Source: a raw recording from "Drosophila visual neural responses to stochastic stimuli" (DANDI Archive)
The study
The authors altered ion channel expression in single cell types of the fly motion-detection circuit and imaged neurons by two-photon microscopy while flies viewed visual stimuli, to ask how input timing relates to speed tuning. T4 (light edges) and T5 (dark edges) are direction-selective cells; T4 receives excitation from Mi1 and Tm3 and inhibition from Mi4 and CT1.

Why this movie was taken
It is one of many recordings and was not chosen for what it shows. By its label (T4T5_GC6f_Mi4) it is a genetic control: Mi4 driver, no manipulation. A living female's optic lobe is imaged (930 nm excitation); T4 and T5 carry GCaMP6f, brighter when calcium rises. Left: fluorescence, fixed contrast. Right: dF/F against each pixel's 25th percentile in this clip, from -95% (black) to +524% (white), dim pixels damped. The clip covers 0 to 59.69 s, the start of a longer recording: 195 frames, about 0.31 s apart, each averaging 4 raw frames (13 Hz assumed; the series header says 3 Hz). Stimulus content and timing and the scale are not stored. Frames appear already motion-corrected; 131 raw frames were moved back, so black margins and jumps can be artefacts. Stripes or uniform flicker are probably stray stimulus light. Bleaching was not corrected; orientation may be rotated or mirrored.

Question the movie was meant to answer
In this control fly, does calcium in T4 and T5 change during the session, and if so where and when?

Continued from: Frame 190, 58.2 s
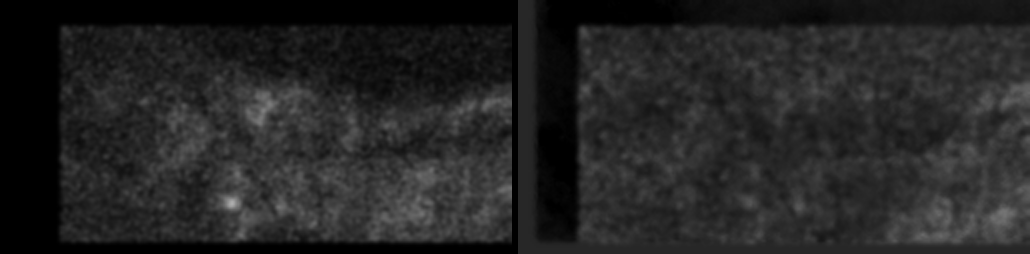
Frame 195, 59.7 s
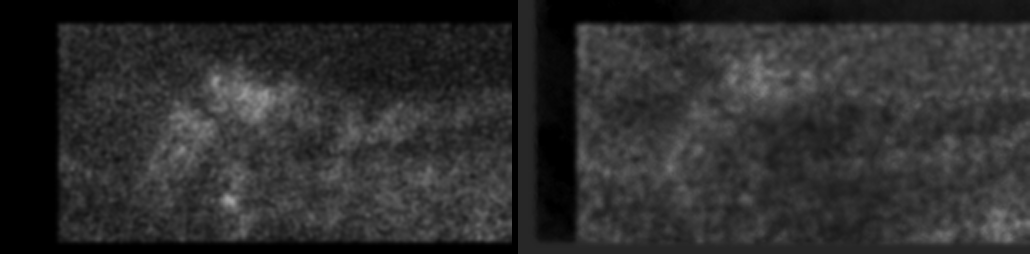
T4/T5 neurites at the band's far end and then at the junction brighten while the stimulus light keeps climbing, so a response to the start of another light phase is likely. The upper band's far end peaks around 58.5 to 58.8 s, at over twice its resting level, and is lost by about 59.4 s. The junction clump rises more slowly to about twice its resting level and broadens, and the curved strand lifts slightly. The band between them never flares, so this is not an ordered wave like those at 33 to 35 s and 45 to 47 s. A short chain of lower spots at 58.8 s fades within about half a second and could be brief activity.

The pattern of far-end arch, junction clump and lower spots resembles the one at 9.5 to 9.8 s, when the light was at the same stage of rising. Recurrence at that stage favours an evoked response over chance movement. It is not decisive, because the frame offset also recurs then, and stimulus-linked movement or a change of depth could brighten the same places.

Calcium therefore does change in this control fly, most convincingly in the four ordered waves at 11 to 14, 24 to 26, 33 to 35 and 45 to 47 s.

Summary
T4 and T5 cells turn local timing differences into direction-selective signals: in T4, Mi1 and Tm3 excite while Mi4 and CT1 inhibit. Their axons end in lobula plate layers, each serving one direction of motion. The two bands seen here are probably such layers, though this is not confirmed.

Light over the unlabelled tissue rises at 8.6 to 13, falls at 21.5 to 26, rises at 32.6 to 38, falls at 46 to 51 and rises again from 57 s. Three other control flies show the same course, so it is probably stimulus light. An ordered calcium wave accompanies each of the first four changes. Two run from curved strand to junction to far end (11 to 14 and 24 to 26 s). Two run in reverse, from far end to strand (32.6 to 35.4 and 45.2 to 47.4 s). Between them, while the light is steady, the bands are mostly at rest, apart from brief local flares at 16.6 to 16.9 and 41.5 to 41.8 s. The strand is active in the first 4 s. Far-end and junction groups brighten as the light first rises, at 9 to 10.5 and 58 to 59.7 s.

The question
Yes: calcium very probably changes, in brief, ordered episodes rather than as a steady trend. Where and when are set by the four waves, in which neighbouring groups rise and clear in turn while other structures stay nearly in place. The waves are very probably visually evoked, because they accompany the light changes and another control fly shows waves at the same seconds with the same reversal of direction. Rising light suggests light edges and T4, falling light dark edges and T5, but the cell type and the stimulus itself are not recorded here. The rises at 9 to 10.5 and 58 to 59.7 s are less secure, since depth or alignment changes may contribute. Slow dF/F rises across the whole field are stimulus light, not calcium.

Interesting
1. The lower band dominates both forward waves (by about 1.3 and 2.4 times) and the upper band both reverse ones (by about 3.4 and 2.1 times), whether light is rising or falling. The bands may be layers with opposite preferred directions, each receiving T4 and T5. Confidence is moderate, with two waves per direction. Aligning the recording to the stimulus log, or showing both edge types in both directions with layer-specific T4/T5 drivers, would test it.

2. The upper band's near tip stays raised from about 25 to 31 s, and the junction and strand after the 47 s wave until about 50 to 52 s, longer than GCaMP6f decay alone should allow. Both follow falling light. Calcium entry may persist at some T5 terminals, or the tissue may drift in depth. Confidence is low. Volumetric imaging with a calcium-insensitive red marker, and a voltage indicator in the same cells, would separate these.

3. Frame offsets recur when the light begins to change (8.3 to 9.5, 21.5 to 23.4 and 57.2 to 59.7 s). The fly may move in response to the stimulus, or the light may mislead the alignment; anatomy moves little across the last two. Confidence in a behavioural link is low. Filming the legs and proboscis while imaging a red reference would test it.

